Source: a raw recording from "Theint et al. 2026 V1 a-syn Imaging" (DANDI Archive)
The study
Lewy body dementias involve alpha-synuclein aggregates in cortical neurons and impaired visual perception. The authors injected primary visual cortex (V1) of Thy1-jRGECO1a mice with alpha-synuclein pre-formed fibrils, which seed aggregates, or a control solution, and imaged the awake mice through a cranial window over the following months.

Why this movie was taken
It is one of many recordings collected to compare spontaneous and visually evoked activity between groups and over time. Mouse 933, awake and head-fixed, faces a black screen 6 months after injection (session 6mpi-spont-01); the file does not say which injection it had. Two-photon imaging of upper-layer V1; jRGECO1a (red calcium indicator, shown in grey) brightens in neurons and their processes when they fire and does not report aggregates. Left: fluorescence, fixed contrast. Right: dF/F in the same field against each pixel's 30th percentile, black 0% to white +60%; faint flickering grain is photon noise. Imaged at 10 Hz, four raw frames averaged per movie frame (0.4 s); 150 frames, 0 to 59.6 s, an excerpt (raw frames 2159-2758 of 3000). Pixels 1.1 µm. Rigidly aligned in plane; motion in depth and bleaching are not corrected; brief events are blurred. The picture may be rotated or mirrored.

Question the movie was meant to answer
How much spontaneous activity is there in this field, in which structures, and when?

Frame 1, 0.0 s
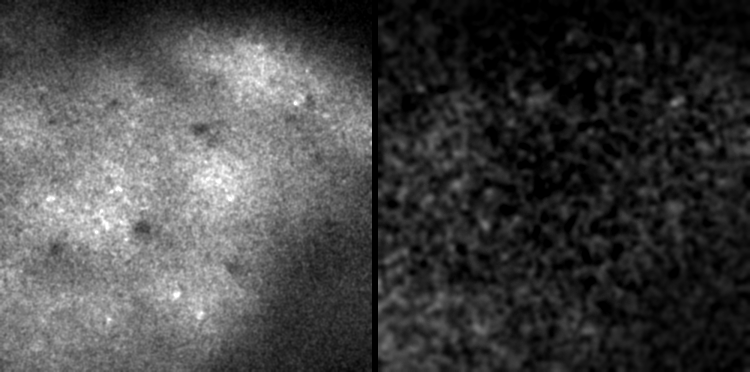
This is upper-layer cortex in V1, where the excitatory neurons that Thy1 typically labels are embedded in neuropil, a dense felt of their dendrites and axons. Spikes and synaptic input let calcium into these cells; it binds the calmodulin part of jRGECO1a and the indicator brightens, then fades as calcium is pumped out. In V1 of Thy1-jRGECO1a lines the half-decay was 110 to 180 ms (PMC6181368), so a brief burst may fill only one or two frames here. With a black screen there is little patterned visual drive, so activity should come mainly from recurrent cortical input, thalamic input and shifts in arousal or movement. Alpha-synuclein is normally a presynaptic protein, and seeded aggregates could alter transmission or excitability, but this mouse's injection is unknown and aggregates are invisible here.

At this moment no cell is clearly firing. The neuropil glows diffusely, with few clearly outlined somata; the small dark gaps are probably unlabelled cell bodies or vessels in cross-section, and the dim margins may lie under surface vessels or the window edge. Bright puncta could be processes, small cells or indicator trapped in lysosomes, where it accumulates in these lines (PMC6181368); only calcium transients would identify them as active. dF/F is mostly photon noise on a neuropil raised by about 6% over most of the field, least from the centre upward, with a few faint spots, one of which coincides with a bright punctum, too weak to call firing from one frame.

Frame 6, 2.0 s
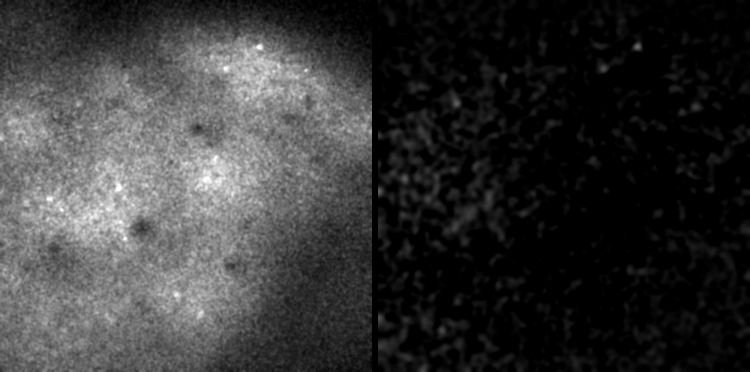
The network stays close to rest, and the neuropil elevation at the start has mostly gone by 0.4 s. That could be calcium clearing after weak shared input, but tissue moving in depth could do the same. At 1.6 s a patch of neuropil roughly 100 µm across, opposite the broad dim margin, brightens by about 11%, and by 2.0 s it is back to about 3%. Many dendrites and axons there may have received a brief common input, and jRGECO1a is fast enough for such a signal to fill a single frame, though one frame cannot exclude local movement.

The clearest local change is a punctum in the bright neuropil near the dim margin, which appears at 0.8 s, peaks around 1.2 s and remains visible at 2.0 s, when a neighbour joins it. It could be a dendrite or axon segment taking up calcium. However, the punctum with raised dF/F at 0.0 s vanished by 0.4 s, so some puncta may be drifting through the focal plane. No soma clearly fires.

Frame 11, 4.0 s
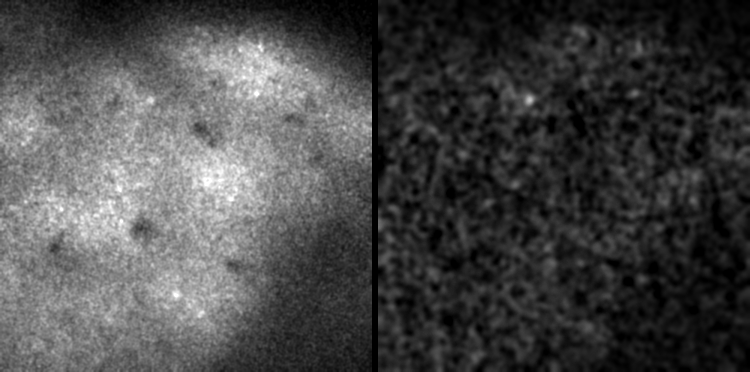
The neuropil across the field brightens together by about 8% at 4.0 s, after staying near baseline with only small, passing fluctuations since 2.0 s. A rise this diffuse, arriving within one 0.4 s step and with no soma standing out, would fit many dendrites and axons receiving a shared input, perhaps from a shift in arousal or a movement. It is nearly equal in bright neuropil and in the broad dim margin, however, so a change in how much light the whole field returns is also possible. It is only one frame so far, and whether it grows or decays will test that.

Tissue displacement is a further alternative, because the puncta change at the same time. The pair near the dim margin is largely gone by 2.4 s, which suits short transients as well as structures leaving focus. Another punctum, faint from 2.4 s, strengthens through 3.6 to 4.0 s, while one clearest at 3.6 s fades; either could be calcium entry into a process or a structure crossing the focal plane.

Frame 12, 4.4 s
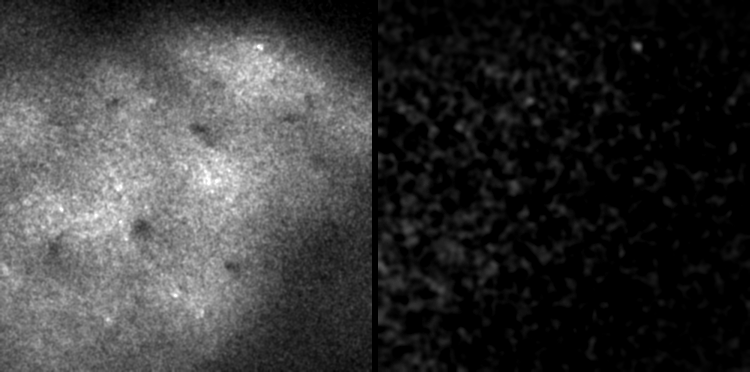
The neuropil rise at 4.0 s collapses from about 8% to under 1% within one 0.4 s step, so it was probably not a sustained network event. Neuropil on the side with the broad dim margin falls to or below its baseline, while the opposite side stays about 2% above it. Ending shared input could lower calcium this fast, because jRGECO1a falls by half in under 0.2 s in this kind of mouse (PMC6181368), but a burst would usually leave more behind, and clearance gives no reason for a one-sided remainder.

Brain movement in depth, perhaps with a slight tilt as the mouse moves or shifts posture, is a reasonable rival, since puncta exchange at the same moment. Neither reading of the 4.0 s rise is excluded.

The punctum that strengthened at 4.0 s has faded, and another appears in the bright neuropil near the upper dim margin, in the place that brightened at 0.8 to 2.0 s. It could be a process taking up calcium again, or may have come back into focus. No soma clearly fires.

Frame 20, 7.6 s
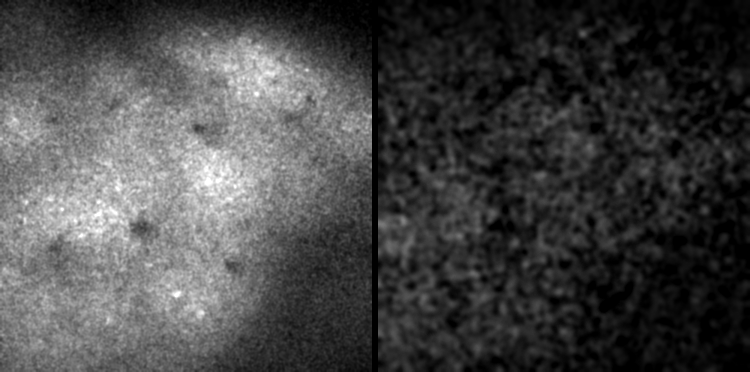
The neuropil moves from just below baseline to a weak, broad elevation, still without a clearly firing soma. Most of the field lies at or below baseline at 4.8 s, recovers patchily by 5.6 s, brightens at 6.0 s except along part of the upper margin, eases at 6.4 s, and at 7.6 s reaches about 8%, strongest opposite the broad dim margin. Because it stays 2 to 4% up from 6.0 s onward before that peak, it lasts longer than the 4.0 s blip, so shared subthreshold input or sparse spiking across many dendrites and axons, perhaps from rising arousal, becomes more plausible. Movement in depth could still produce part or all of it.

The punctum near the upper margin is brightest at 4.8 to 5.2 s and fades from 5.6 s. That time course suits calcium entering a process over several frames, but this is a permanently bright structure that already flared at 0.8 to 2.0 s, so changing focus could do the same. Two lower puncta that look bright at 7.6 s show little dF/F, so their brightness is mostly resting fluorescence, not new activity.

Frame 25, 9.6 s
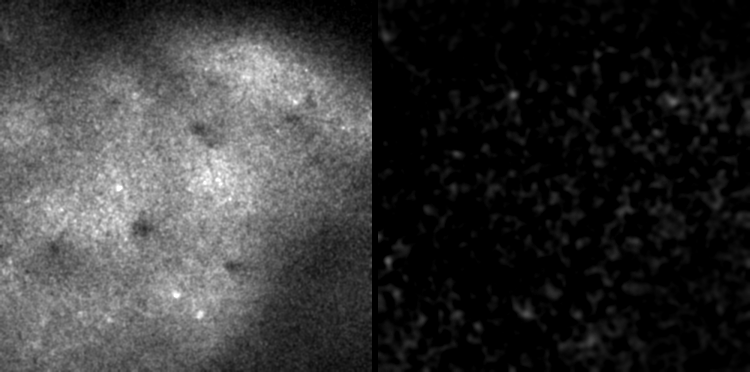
The neuropil loses the elevation it had at 7.6 s, and by 9.6 s most of the field is at or below baseline. The decline is uneven: raised patches shift from place to place through 8.8 s, one upper region drops sharply at 9.2 s while the opposite side and the lower field stay up, and then nearly everything falls by 9.6 s. Calcium clearance after weak shared input could explain the first part, since about two thirds of the rise remains at 8.0 s, but not the later stepwise, regional drop below baseline. Tissue tilting or sinking is probably the main cause of that.

Two neighbouring puncta in the upper neuropil brighten in sequence. One is visible from 8.0 to 8.8 s; the other emerges at 8.4 s, peaks at 9.2 s and is fading at 9.6 s. The second rises and decays like a calcium transient in a process, but puncta at the field's edge, in the lower neuropil and near the upper margin come up with it at 9.2 s. Structures this far apart appearing together fit a new focal depth better. No soma clearly fires.

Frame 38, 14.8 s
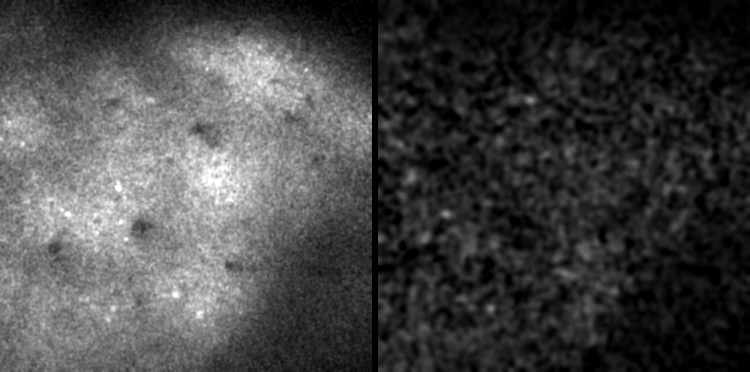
The neuropil falls to its lowest level of the movie so far, then rebounds to a broad elevation of about 7%, similar to those at 4.0 and 7.6 s. From 10.0 to 12.0 s the side opposite the broad dim margin stays at or below baseline while neuropil above that margin is weakly raised, by about 8% at 10.0 s and 1 to 3% afterward. Signal is almost absent everywhere at 13.2 s and lowest at 13.6 s, about 7% below baseline. It is back near baseline by 14.0 s and up nearly everywhere by 14.8 s, least in the dim margins.

This climb over about 1.2 s could be shared input to many dendrites and axons, perhaps as arousal rises. Unlabelled gaps brighten about as much as the neuropil around them; they contain out-of-focus light from it, so this does not separate calcium from a general change in returned light. Movement in depth is a strong rival: several puncta appear together at 14.8 s, while one seen at 14.0 to 14.4 s is lost. No soma clearly fires; whether the rise decays smoothly will help decide.

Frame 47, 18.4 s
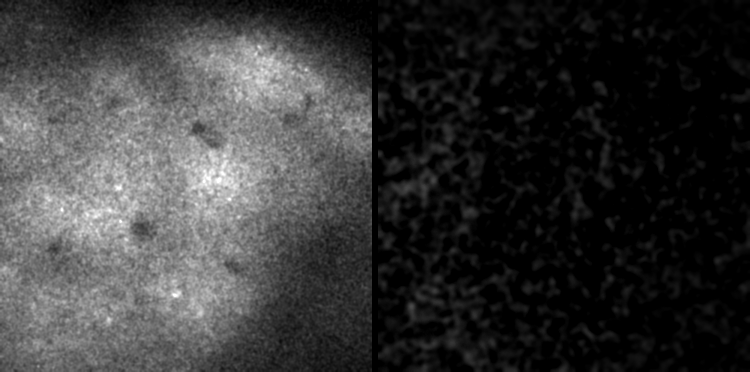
The broad neuropil elevation decays in part, then returns. By 15.2 s it has halved, falling across the upper field and toward the broad dim margin while the lower field opposite stays raised. Halving in 0.4 s is compatible with calcium clearing from jRGECO1a. A second rise follows at 16.0 to 16.4 s, about 5% on average but 11% in neuropil beside the broad dim margin, where it ends a diagonal band. Weak patches persist in shifting places through 17.6 s, and by 18.4 s most of the field is at or below baseline, except a strip opposite the broad dim margin. Repeated shared input could give two such rises; the final one-sided drop also fits tilt or movement in depth.

One punctum in the lower neuropil is a better candidate for activity: it appears at 14.8 s, peaks at 15.2 s, is still clear at 16.4 s and fades through 17.2 s, all in the same place, while the field changes around it. Lasting more than 2 s, it would need repeated firing of a dendrite or axon segment rather than one transient; slow passage through focus remains possible. Other puncta appear too briefly to interpret, and no soma clearly fires.

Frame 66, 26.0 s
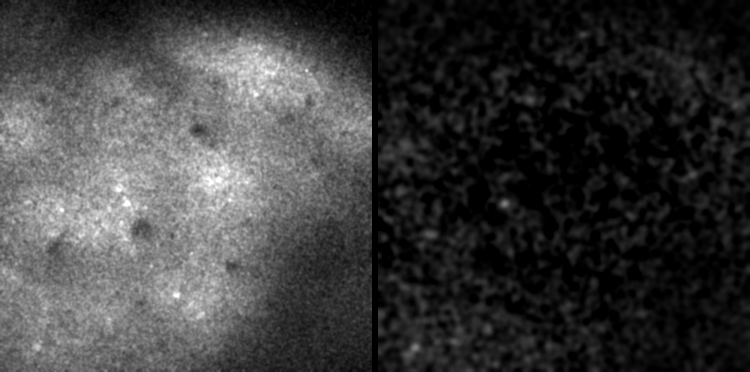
The neuropil continues to fluctuate weakly, with no sustained network event and no soma clearly firing. From near baseline it becomes patchily raised at 19.6 s, broadly so at 20.8 s by about 4%, then declines slowly to just below baseline by 23.6 s. At 24.8 s the rise returns strongest between the centre and the broad dim margin, but by 26.0 s that region is back near baseline while the periphery and lower field stay slightly up. The gradual swell and decline around 20.8 s could be weak shared input; the shifting patches afterward fit small local inputs or movement in depth, and the neuropil alone does not separate them.

More informative is a punctum beside the lower central gap, raised in dF/F at 19.6 s, absent at 20.8 to 24.8 s, and back in the same place at 26.0 s. Another near the lower edge, nearly 190 µm away, follows the same pattern. Two processes, perhaps of one neuron, may be active together, but structures this far apart returning as a pair fit tissue revisiting a similar depth at least as well.

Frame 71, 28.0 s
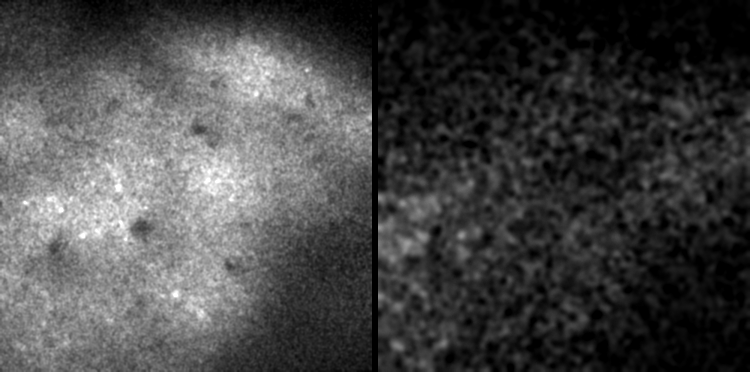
The neuropil dips briefly, then recovers, with a local build-up opposite the broad dim margin. The upper field drops a few percent below baseline by 26.8 s while the lower field holds up better, which could be tilt or movement in depth. Calcium signal returns broadly at 27.2 s. By 28.0 s it is strongest in a patch opposite the margin, which has climbed to about 15% over three frames. Local input to intermingled dendrites and axons could produce this, but new puncta come into view nearby at 28.0 s, so tissue entering focus remains a strong rival. Its decay will help decide.

The punctum beside the lower central gap stays in place at 26.4 s, weakens at 26.8 s and is lost by 27.2 s. Its distant partner near the lower edge fades on nearly the same course, so the pairing seen at 19.6 and 26.0 s holds. Coming and going together points to a shared cause, most simply a shared change in focus, though coupled activity is not excluded. No soma clearly fires.

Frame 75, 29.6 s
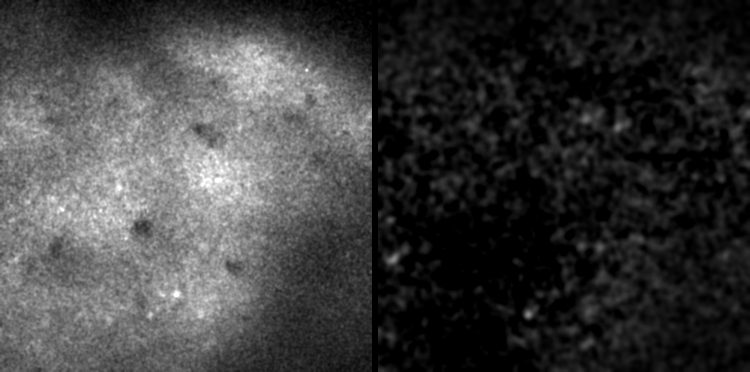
The neuropil reaches its strongest broad rise so far. The patch opposite the broad dim margin falls by half at 28.4 s, to about 7%, level with its surroundings; that drop is within what jRGECO1a can do, so it does not exclude local input. At 28.8 s almost the whole field then brightens by about 11%, and by 17% in the upper neuropil on the side of the dim margins. At 29.2 s the rise survives mainly on that side while the opposite neuropil is near 2 to 4%, and by 29.6 s the lower field around the gaps is slightly below baseline. Overall 43% remains after 0.4 s, which would suit calcium clearing from many dendrites and axons after a shared input.

The puncta argue that the tissue has also moved. One at the field's edge holds its signal from 29.2 to 29.6 s. Two neighbours in the lower neuropil hand over: one at 28.8 s, both at 29.2 s, only the second at 29.6 s. The edge punctum and that second neighbour were last raised together at 9.2 to 10.0 s, so the plane has probably returned to a similar depth. A network event and displacement may coincide here, as when a mouse moves. No soma clearly fires.

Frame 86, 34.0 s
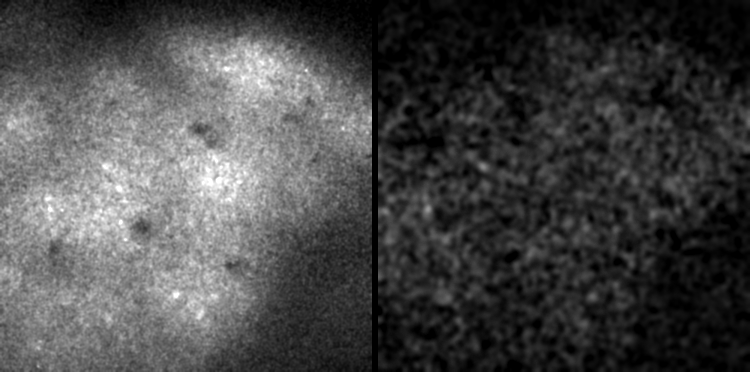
The neuropil sinks through a long quiet spell, then rebounds as a broad elevation of about 9%. At 30.4 s the side opposite the broad dim margin is raised while the other side is at or below baseline, a reversal of the one-sided loss at 29.6 s. The signal thins through 32.0 to 32.4 s, lies about 4% below baseline at 32.8 to 33.2 s, then returns by 34.0 s across most of the field, least in the dim margins. Shared input after a change in arousal could produce this rebound, but so could the brain settling back after a movement.

The sharpest event is at 30.4 s. A punctum at the field's edge, opposite the broad dim margin, and several in the lower neuropil, spread over about 200 µm, all jump within one frame. The edge punctum goes from near zero to about 40%, falls to 15% at 30.8 s and is almost gone at 31.2 s; the brightest lower ones fall faster. That course suits calcium transients in several processes firing together, and these are among the best candidates so far. However, the puncta of 29.6 s vanish at the same moment, so the plane is shifting and a collective pass through focus is at least as likely. No soma clearly fires.

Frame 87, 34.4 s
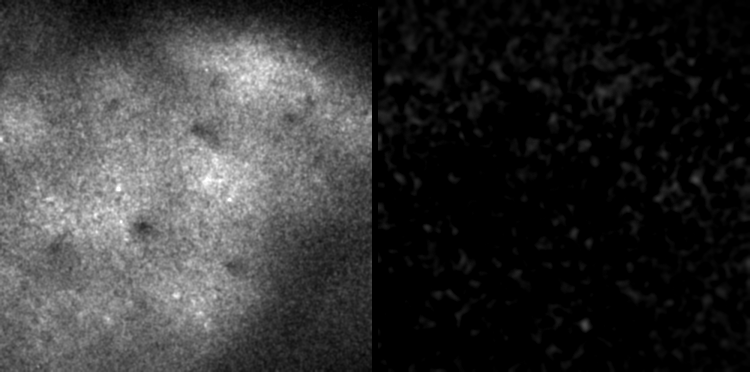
The broad neuropil elevation at 34.0 s collapses within one 0.4 s step, from about 9% above baseline to 3% below it. Neuropil in the lower field and around the central gaps is lowest, while the upper field and the part toward the broad dim margin keep a faint patchy signal. Speed alone does not exclude calcium, since jRGECO1a in these mice falls by half in under 0.2 s (PMC6181368). But clear transients in other recordings of this study usually keep about half their peak one frame later, and here nothing remains: the neuropil simply returns to the low level it had at 33.2 s. A shared burst lasting a single frame is therefore possible but not the natural reading.

The pattern of puncta across the field shows no clear shift, so movement in depth is not demonstrated either. A brief displacement that reverses, or a change in returned light, could give such a one-frame step.

The two puncta raised at 34.0 s opposite the broad dim margin are lost with the neuropil, and one appears in the lower neuropil. That one could be an active process, but one frame cannot separate it from a structure entering focus. No soma clearly fires.

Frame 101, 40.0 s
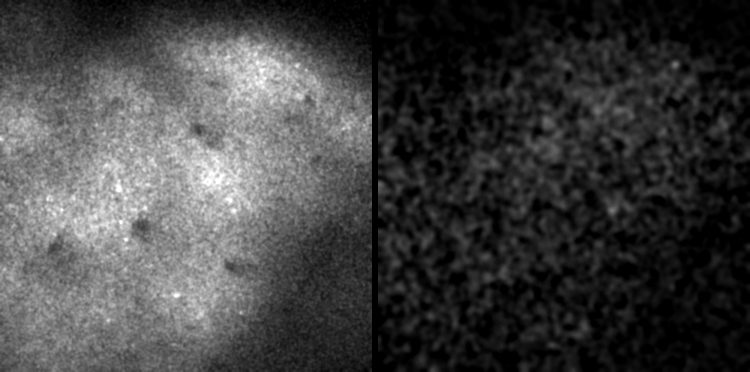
The neuropil cycles through another rebound, a deep low and an abrupt recovery. From about 5% below baseline at 34.8 s it is broadly raised at 35.2 to 35.6 s, keeps mainly a faint upper signal at 36.4 s, and at 37.2 s reaches the lowest level so far, about 7% below baseline across the whole field. Recovery is halting: patchy at 38.4 s, mainly toward the broad dim margin at 39.2 s, and low again at 39.6 s. Then within one 0.4 s step the field jumps to about 6% at 40.0 s, strongest from the centre into the upper field. A slow rise in arousal would not build like this; a sudden shared input could, and so could the plane snapping back after a movement. The whole-field dip at 37.2 s is hard to explain by calcium falling in resting neuropil alone.

One punctum in the bright upper neuropil, faint from 35.6 s, is clearest from 36.4 to 39.2 s, even when its surroundings go dark. Sustained calcium in a process is possible. However, it is missing at 40.0 s, when the neuropil is high, so it may be a bright structure in focus only at the displaced depth. The puncta new at 40.0 s cannot be judged yet, and no soma clearly fires.

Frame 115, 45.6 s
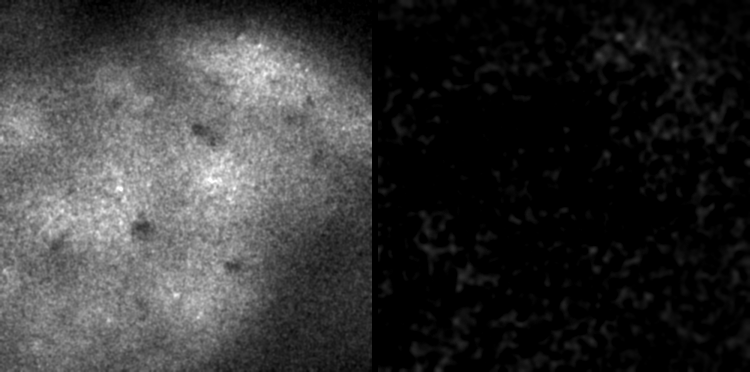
The neuropil loses the broad elevation of 40.0 s in two steps: about half remains at 40.4 s and none by 40.8 s. That graded fall is what jRGECO1a would show as calcium clears after a brief shared input, so this rise is among the better candidates for a weak network event, though movement can fade in steps too. What follows is regional. At 42.0 s raised signal runs diagonally from the upper neuropil while the lower field is dark; by 42.8 s the pattern has reversed, with the lower field up and the upper field opposite the dim margin down. Local inputs could do this, and so could tilt; the neuropil alone does not decide. Signal then weakens and by 45.6 s the centre is several percent below baseline.

A punctum in the upper neuropil brightens from 40.4 s, peaks at 40.8 s, just as its surroundings fall, and holds a lower level through 42.8 s in the same place. It is the bright structure near the dim margin that already flared at 0.8 to 2.0 and 4.4 to 5.2 s. A process firing repeatedly would do that, but its changes partly follow those of other puncta across the field, so refocusing is at least as likely. No soma clearly fires.

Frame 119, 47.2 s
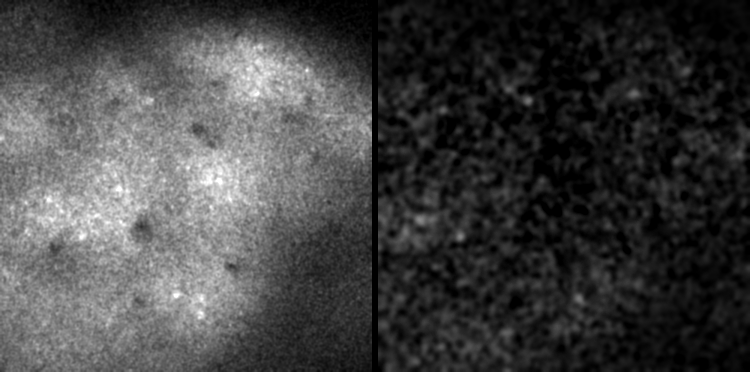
The neuropil climbs out of the 45.6 s low unevenly. At 46.0 s signal returns in the lower field and toward the broad dim margin while the opposite side stays dark. After a small dip at 46.4 s that side recovers too by 46.8 s, and at 47.2 s the rise is broad, about 5%, and strongest in a patch opposite the dim margin. Shared input building over about a second could do this, but puncta change in step with it, so tissue moving back toward focus probably contributes.

A punctum in the lower neuropil emerges at 46.4 s and holds its place through 47.2 s, while two bright neighbours, visible before it, show little dF/F. Calcium entering one process is plausible. But the punctum beside the lower central gap lasts from 46.0 to 46.4 s with its distant partner near the lower edge, as at 26.0 s, and this lower punctum also followed that pair by one frame at 26.4 s. The same order of appearance twice fits the plane passing the same depths again; linked processes firing in sequence would be the neural alternative. Upper puncta come and go faster. No soma clearly fires.

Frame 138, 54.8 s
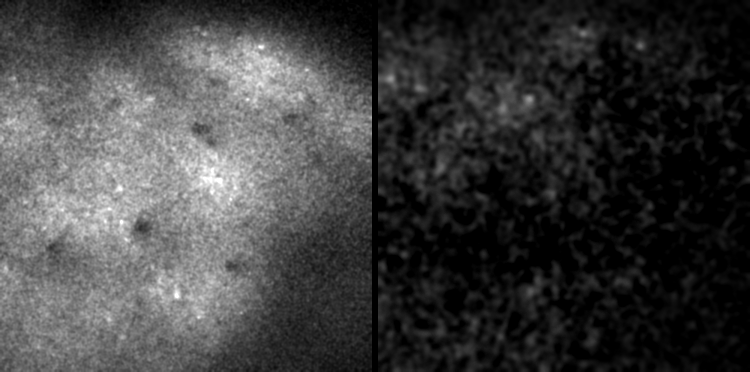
The neuropil has one brief field-wide rise and several regional ones, with no soma clearly firing. At 48.4 s a diagonal band is raised, up to 11% beside the broad dim margin, while the upper field opposite it is dark. At 49.2 s the whole field rises to about 9%, and by 49.6 s it is back at baseline. A one-frame shared burst is possible, but clear transients in other recordings of this study usually leave a larger remainder.

From 50.4 s the upper field opposite the broad dim margin does something new: it jumps by about 15% while the rest stays near baseline, eases by 51.2 s, and is reversed at 51.6 s. A weak broad recovery at 52.4 s is lost by 53.6 s, and at 54.4 to 54.8 s the same upper region is again 14 to 17% up. Local input returning to one patch of dendrites and axons would fit; its position beside a dim margin makes tilt a serious rival.

A punctum in the upper neuropil, weak through much of the 30s and early 40s, is now raised in most frames, brightest at 49.2 and 51.2 s. Many structures across the field shift on the same slow course, so it has probably drifted into focus. The lower candidate of 47.2 s drops at 47.6 s but reappears at 48.8 s and later, so it does not decay like one transient.

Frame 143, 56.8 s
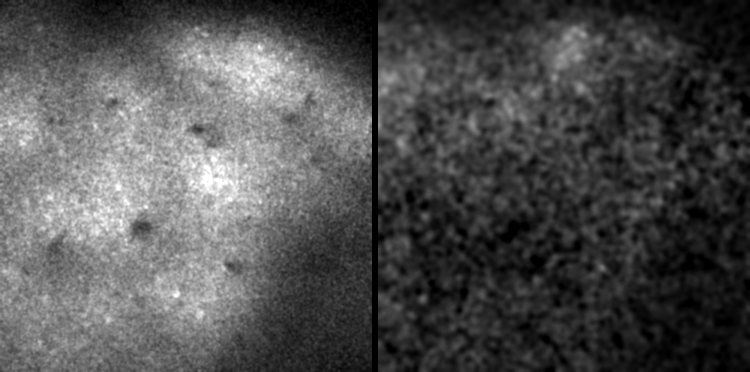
The neuropil climbs to one of the two strongest rises of the movie. At 55.2 to 55.6 s the side toward the broad dim margin lies a few percent below baseline while the opposite upper field keeps about 8%, so the field as a whole is near baseline rather than deeply low. Signal returns thinly at 56.0 s, reaches about 7% at 56.4 s and 12% at 56.8 s, and 26% in the upper region that was already raised at 50.4 and 54.4 s, with a patch beside the upper dim margin. This graded build-up over about 1.2 s, centred where the signal has kept returning, is what rising shared input to dendrites and axons would give, and is the best place so far to suspect it. Tilt could also brighten a region beside a dim margin, so it is not proven.

Two puncta are better separated from the background. One near the upper dim margin, faint at 55.2 s, is brightest from 55.6 to 56.0 s and lost by 56.8 s; another in the upper neuropil is clearest at 56.0 s, weakens by 56.4 s and is then gone. Both stand out less as their surroundings brighten, which suits brief calcium entry into processes, but also structures in focus only at a displaced depth. No soma clearly fires.

